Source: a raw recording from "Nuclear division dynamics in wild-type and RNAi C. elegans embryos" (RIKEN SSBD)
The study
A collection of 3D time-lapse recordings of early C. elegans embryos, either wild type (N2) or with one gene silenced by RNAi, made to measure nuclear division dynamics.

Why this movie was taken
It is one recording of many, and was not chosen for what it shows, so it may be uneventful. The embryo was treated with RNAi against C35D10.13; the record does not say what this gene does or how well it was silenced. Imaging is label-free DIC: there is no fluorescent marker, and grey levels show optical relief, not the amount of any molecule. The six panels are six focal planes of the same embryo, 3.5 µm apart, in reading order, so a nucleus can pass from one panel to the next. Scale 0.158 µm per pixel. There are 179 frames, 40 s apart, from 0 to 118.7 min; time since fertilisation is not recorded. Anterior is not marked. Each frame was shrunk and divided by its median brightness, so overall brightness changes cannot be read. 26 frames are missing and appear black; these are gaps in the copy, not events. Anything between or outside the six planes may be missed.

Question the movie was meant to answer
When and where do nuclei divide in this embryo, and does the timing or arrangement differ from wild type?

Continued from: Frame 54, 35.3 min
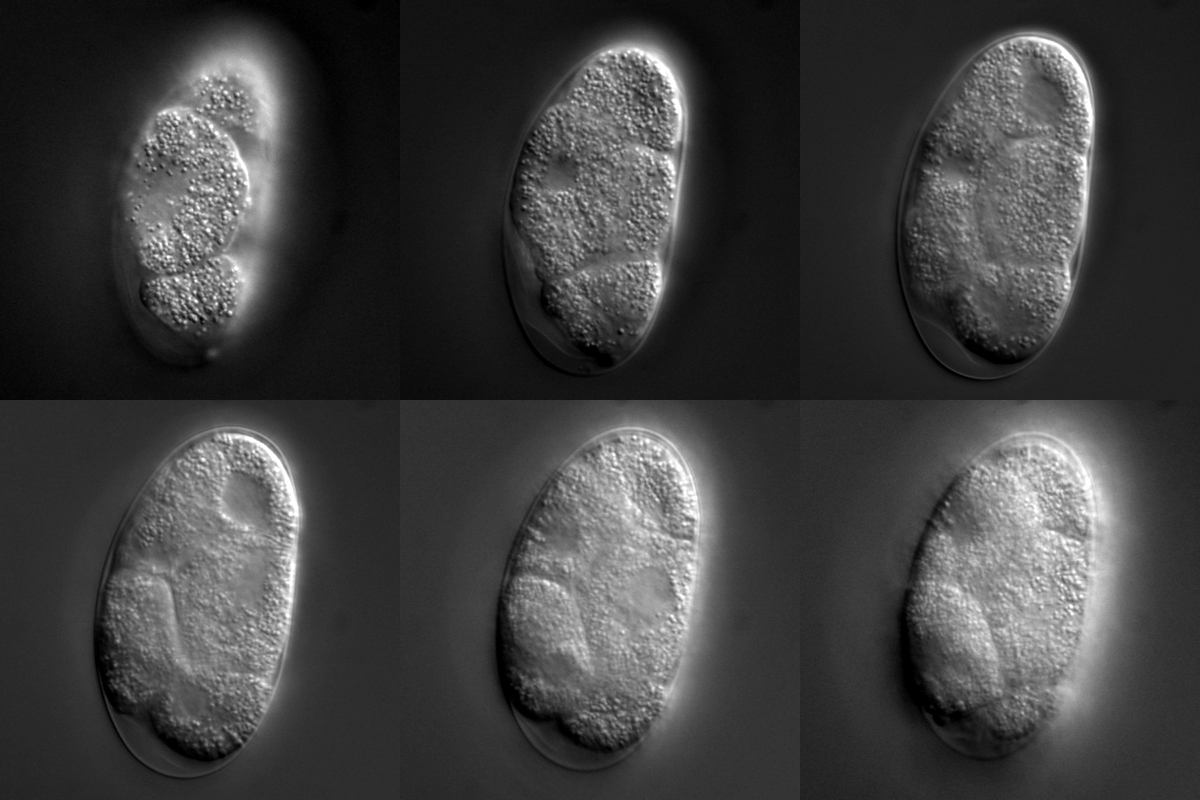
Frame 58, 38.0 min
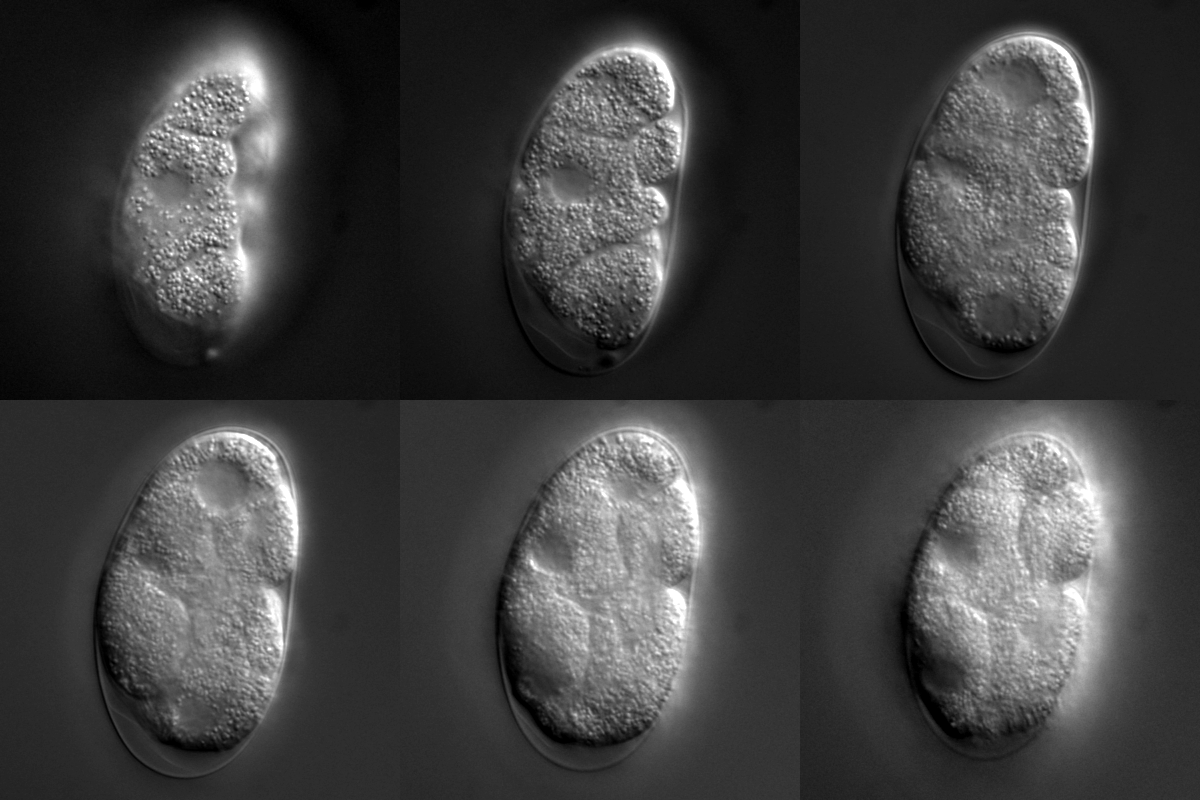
EMS is now dividing along the anterior–posterior axis, roughly 3–4 minutes behind the AB cells. Its nucleus fades by 36.0 min, so the envelope has probably broken down. By 36.7 min EMS has lengthened along the embryo, and its ventral side dips inward. At 37.3 min the dip is a sharp furrow in several planes, and by 38.0 min it separates two bulging lobes: prospective E beside P2 and MS beside the anterior AB cells. Closure of the furrow is not resolved. In wild type, Wnt and Src signals from P2 turn the EMS spindle onto this axis, so the orientation suggests that this signalling works, but DIC cannot show endoderm fate.

The upper ABp and ABa daughters regain distinct nuclei, placing them in interphase. The border between EMS and ABp's lower daughter also sharpens. P2 keeps a large, smooth nucleus that returns toward its centre, so its earlier ventral shift was not an immediate prelude to division. The order AB, EMS, then P2 still looks wild-type-like.

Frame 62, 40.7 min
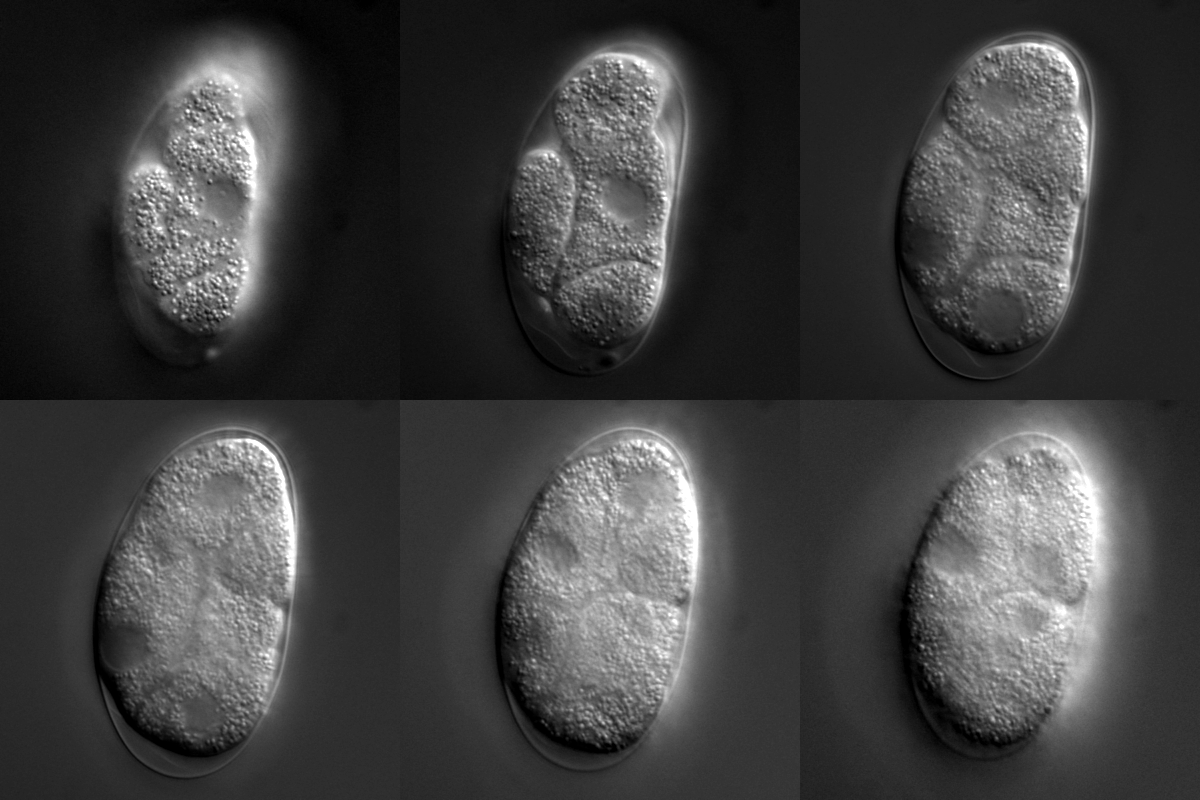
The embryo is probably rolling about its long axis inside its shell as EMS completes division. Mostly after 39.3 min, ABp's upper daughter and its nucleus swing ventrally. ABa's lower daughter rises along the dorsal side into the uppermost planes, its nucleus climbing about two planes, while the EMS daughters sink. Cells near the axis, P2 and ABa's upper daughter, shift less, as a roll predicts, and the shell-bound polar body stays put. Chiral cortical flows and the mount's compression could drive it, though individual cell migration probably contributes. The earlier ventral spread of ABp's upper daughter may have been its start.

In the deepest planes, two yolk-poor areas now flank the E–MS border, probably their re-forming nuclei. P2's nucleus loses its crisp outline and becomes a broader, diffuse clear zone, suggesting mitotic entry, although rolling could defocus it. If so, the order AB, EMS, P2 still matches wild type.

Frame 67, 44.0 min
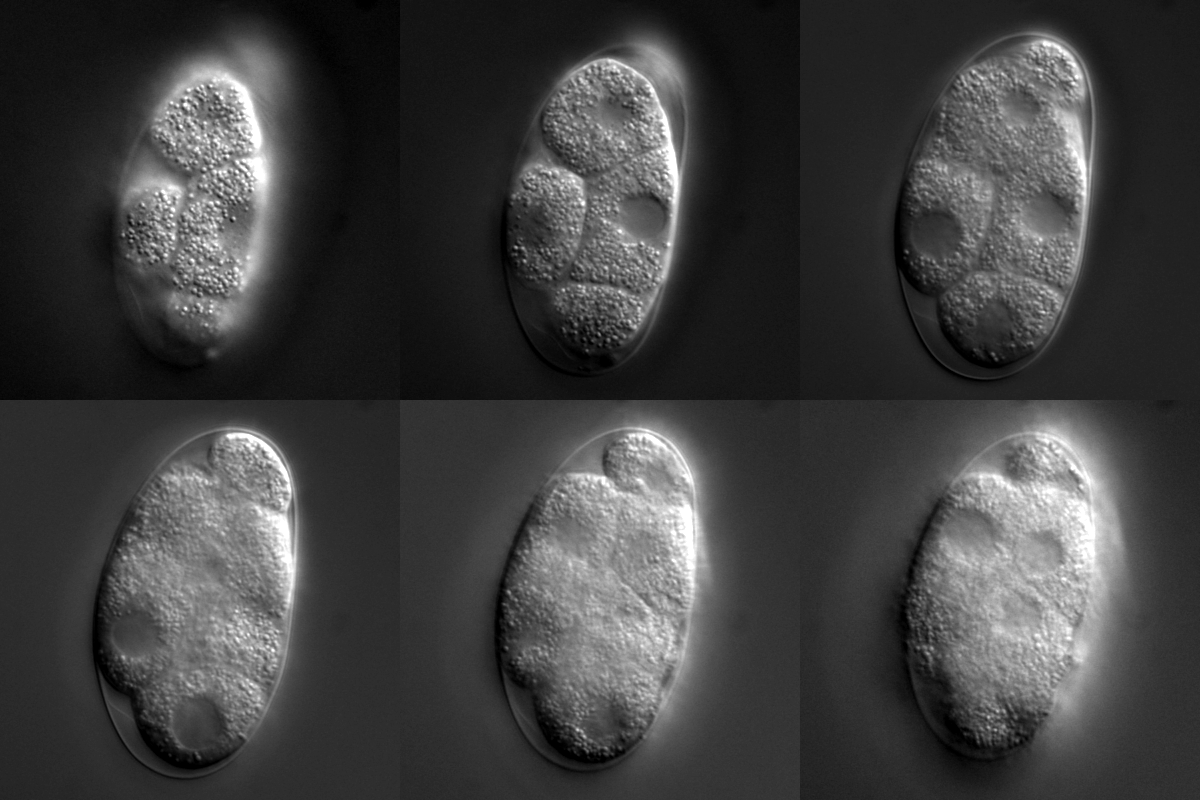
P2 divides unequally, bringing the embryo to roughly the eight-cell stage, so its diffuse nucleus at 40.7 min was indeed mitotic entry. A cleft first cuts into the posterior cell at 41.3 min, and by 42.0 min a small rounded lobe, prospective P3, bulges at the posterior pole in the deeper planes. Its larger sister, prospective C, occupies the upper planes and regains a nucleus by about 43–44 min; P3's is less clear. After the roll, deep means ventral, so dorsal C and ventral-posterior P3 match wild type. There, PAR polarity displaces the spindle, giving P3 less cytoplasm and the germline determinants, which DIC cannot show.

P2's furrow follows EMS's by about 4 minutes, completing the order AB, EMS, P2. The AB granddaughters have large, smooth interphase nuclei. ABp's upper daughter and ABa's upper daughter sink by about one plane, so rolling or local rearrangement probably continues modestly. A cleft deepens between ABa's two daughters. Nothing looks clearly abnormal.

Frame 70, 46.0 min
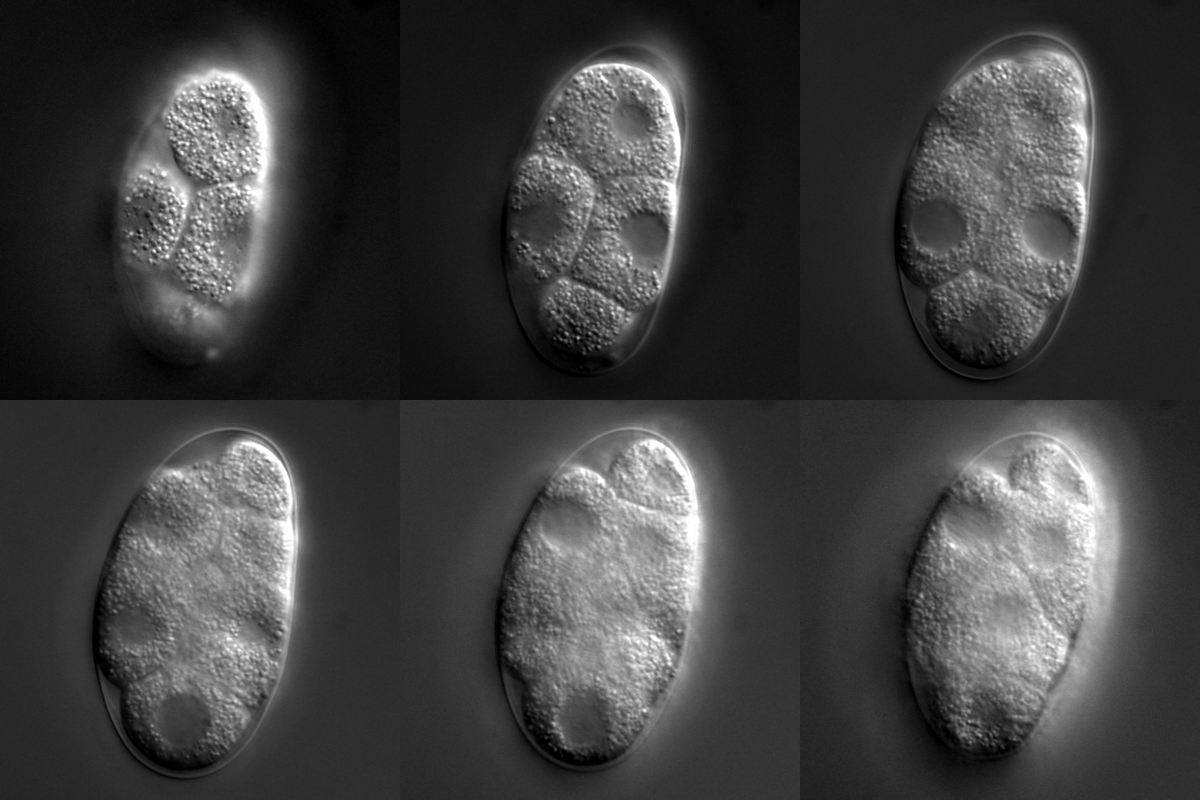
The embryo stays at roughly eight cells and rearranges, with no new division. The AB granddaughters are still in interphase: the nuclei of ABa's two daughters and ABp's upper daughter remain large, round and yolk-free, about 12–13 minutes after the AB anaphases. Wild-type AB granddaughters divide soon after such an interval, so this shows no clear delay. C's nucleus is now a crisp, compact disc, confirming that its envelope has re-formed after P2's division, while P3's nucleus remains unclear.

Dorsal cells rise while anterior and ventral cells sink. The nuclei of C and ABa's lower daughter come up by about a plane, as does a nucleus beside P3, probably that of ABp's lower daughter. ABa's upper daughter leaves the uppermost plane. The roll therefore probably continues, but C and ABa's upper daughter, both near the axis, moving oppositely suggests tilting or cell-by-cell repacking as well. The cell beside P3 also rounds into the posterior space, deepening the cleft between them, probably through cortical actomyosin tension.

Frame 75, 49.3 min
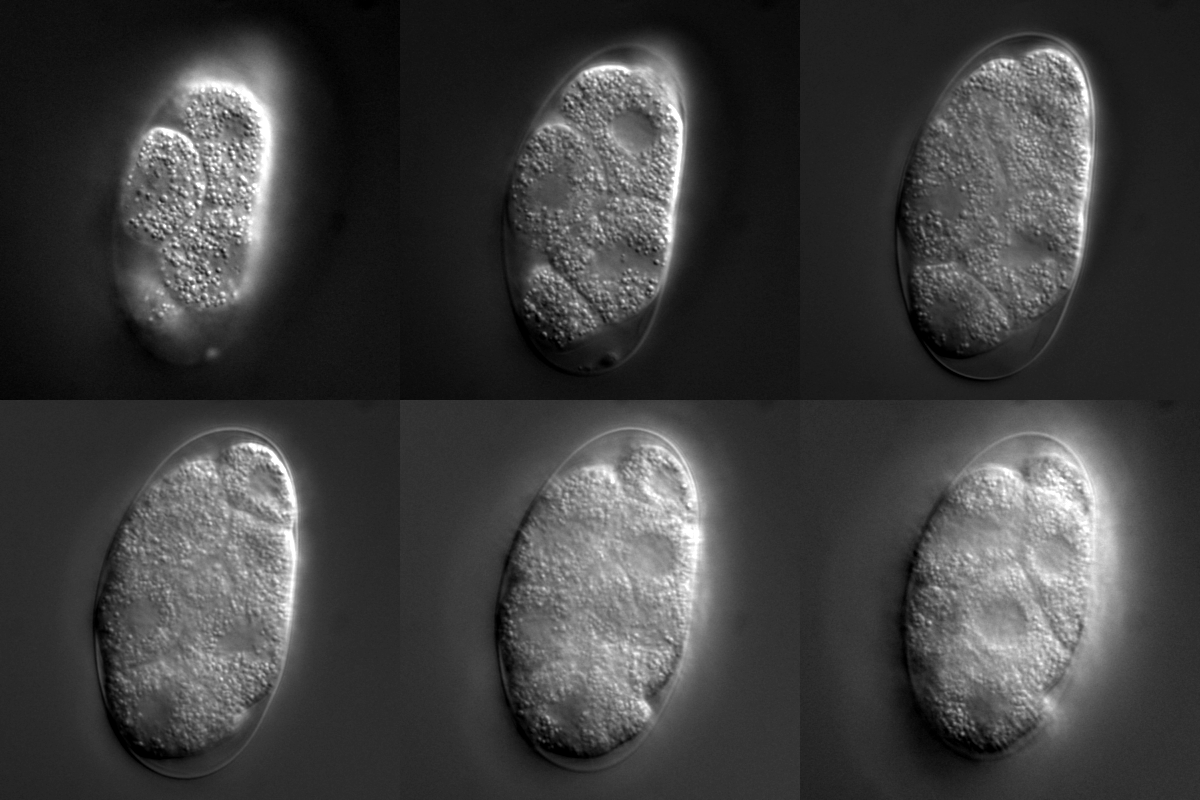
The four AB granddaughters enter mitosis nearly together while the EMS and P2 descendants remain in interphase. ABa's lower daughter and ABp's upper daughter lose their round nuclear outlines from about 48 min, leaving irregular clear zones by 49.3 min. The nuclei of ABa's upper daughter and the presumed lower ABp daughter fade too. Envelopes have probably broken down and spindles are assembling; no furrow is visible. This comes about 16 minutes after the AB anaphases, close to wild type.

C keeps a crisp nucleus, the presumed MS and E nuclei become clearer in the deepest planes, and P3's nucleus, unclear before, is now resolved. One nucleus per cell supports successful EMS and P2 divisions.

ABa's lower daughter slides posteriorly along C, its upper sister shifts dorsally, and ABp's upper daughter reaches farther anteriorly. This circulating repacking closes the dorsal-anterior cleft and opens an anterior gap, so a simple roll is insufficient; cortical tension and mitotic rounding probably contribute.

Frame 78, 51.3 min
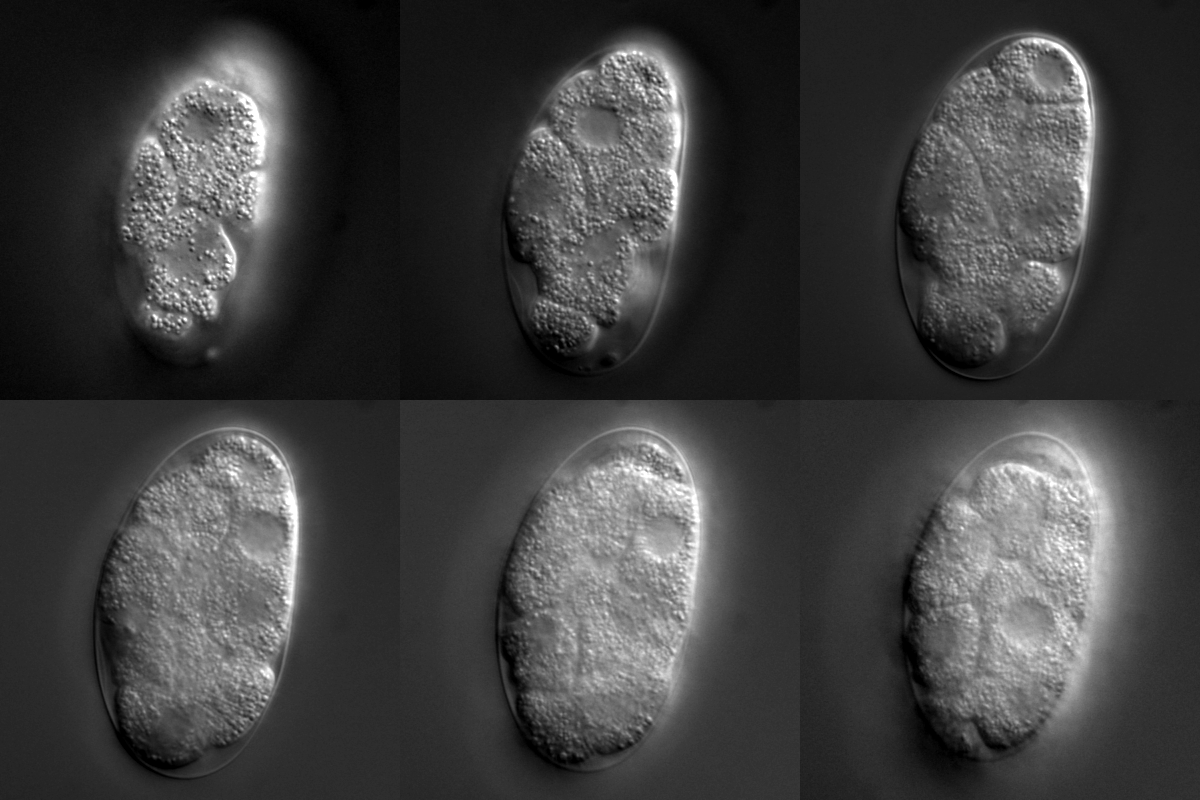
The AB granddaughters are now dividing, taking the embryo from eight cells toward twelve. In the upper planes, one anterior AB cell stretches by 50.0–50.7 min around a lengthening yolk-poor zone. A notch then deepens between two lobes by 51.3 min, with separate clear areas on either side, as expected for anaphase followed by an actomyosin furrow. Rounded anterior lobes and a new cleft in the deepest plane suggest that its cousins are dividing almost synchronously. Complete closure is not resolved, and the rolling makes individual AB names uncertain. These furrows come about 17 minutes after the previous AB division, close to wild type.

C, P3 and the presumed MS and E cells keep smooth, crisp nuclei, so they remain in interphase and the lineage order holds. The embryo now turns back. P3's nucleus climbs one to two planes and E's about one, C's crosses the upper face dorsally by about 5 µm, and MS's shifts a few micrometres the opposite way below. Earlier, upper cells moved ventrally and dorsal cells rose, so this is a coordinated roll in the reverse sense, not a continuation. Its coincidence with the AB furrows suggests that forces in the dividing cells contribute, opening anterior gaps as well, though DIC cannot show them.

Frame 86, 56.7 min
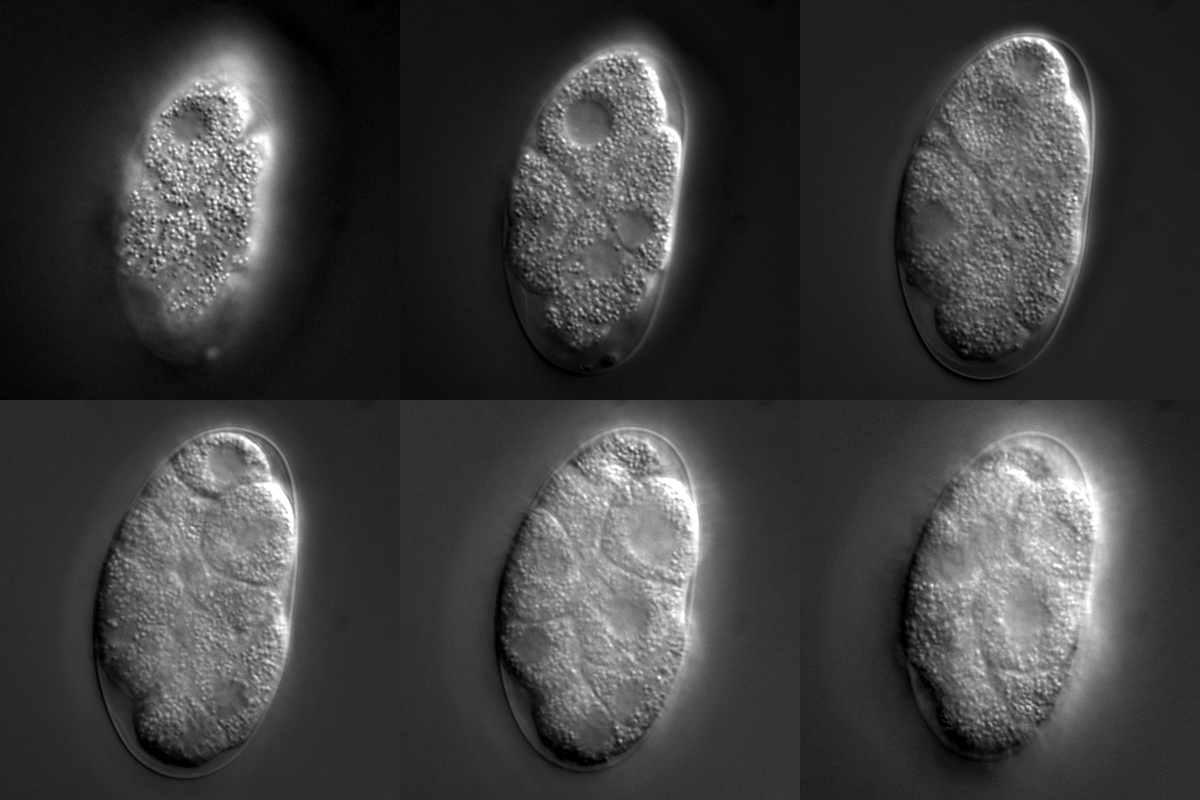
The AB great-granddaughters have left mitosis, so the embryo is probably at the twelve-cell stage. Anterior clefts deepen into boundaries, and by 56.7 min several smaller, smooth nuclei lie in separate cells of the upper and lower planes, as expected once envelopes re-form and exclude yolk. Not all eight can be counted. The anterior lobes then flatten together and narrow the gaps, probably as mitotic cortical tension relaxes and adhesion spreads the contacts.

MS and E now seem to be entering mitosis. Their crisp nuclei become broader, softer clear zones by 56.0–56.7 min, and presumed E rounds up behind a smooth, arched border. No furrow is visible, so this remains tentative, but about 19 minutes after EMS's furrow it would be close to wild type. C and P3 keep clear nuclei, preserving the lineage order.

P3 and E's nuclei sink by about a plane, reversing their earlier climb, while MS's rises slightly; local repacking therefore fits better now than continued rolling.

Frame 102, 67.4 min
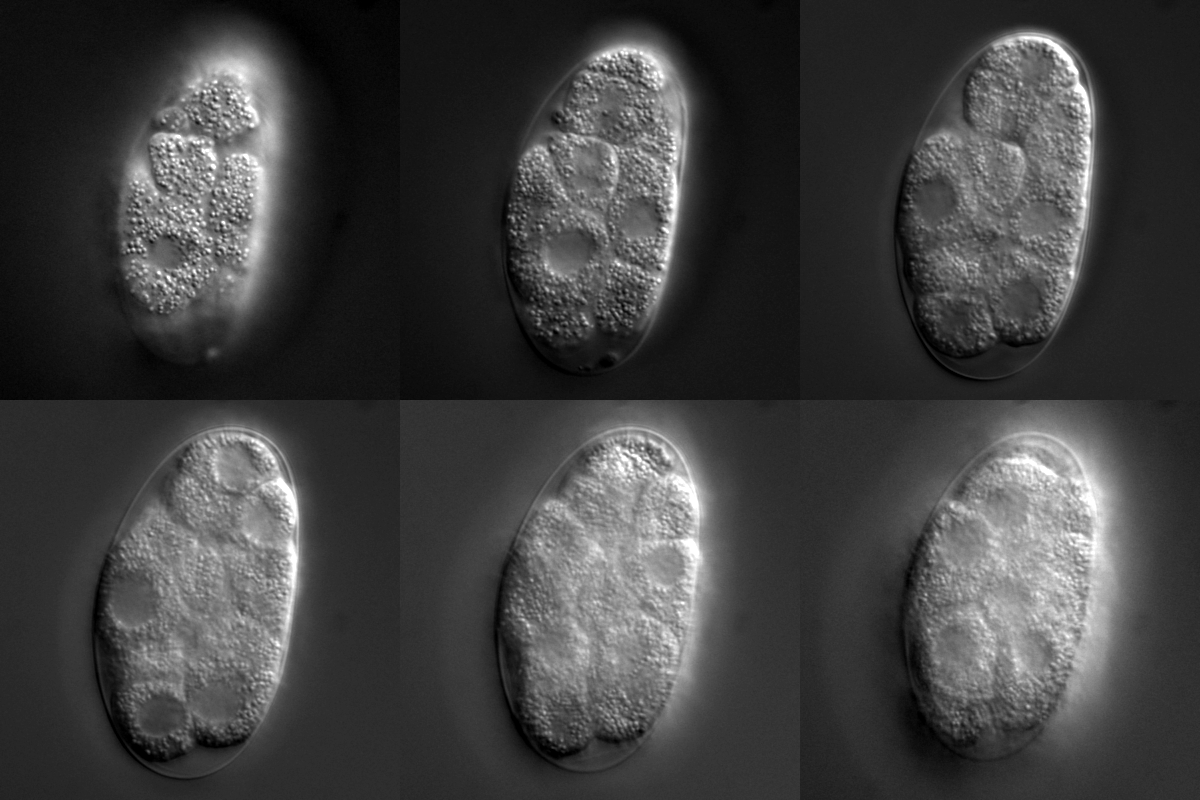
MS and E divide first and C follows, probably giving an embryo of about fifteen cells. The suspected mitotic entry in MS and E was real. Their clear zones lengthen at 58.7–59.3 min, MS's along the embryo, and by 60.7–61.3 clefts on their outer side separate new cells, about 22–24 minutes after EMS's furrow. Two smaller nuclei then lie behind P3, presumably Ea and Ep, with the MS daughters ahead of them in the deepest planes.

C divides about 23 minutes after P2's furrow. Its nucleus, still crisp at 58.7 min, fades by 62.0–62.7, and a granule-poor zone stretches along the embryo by 64.0. A waist at 65.4 becomes a cleft between anterior and posterior daughters by 67.4, when the anterior one already has a nucleus re-forming.

In wild type, Ea and Ep next ingress to start gastrulation; no ingression is evident here. P3 keeps a smooth nucleus, still the last to divide. The AB cells enlarge their nuclei through interphase, and two settle side by side at the anterior pole. About 16 minutes after their last furrows, their next round is probably close. The order still looks wild-type-like.

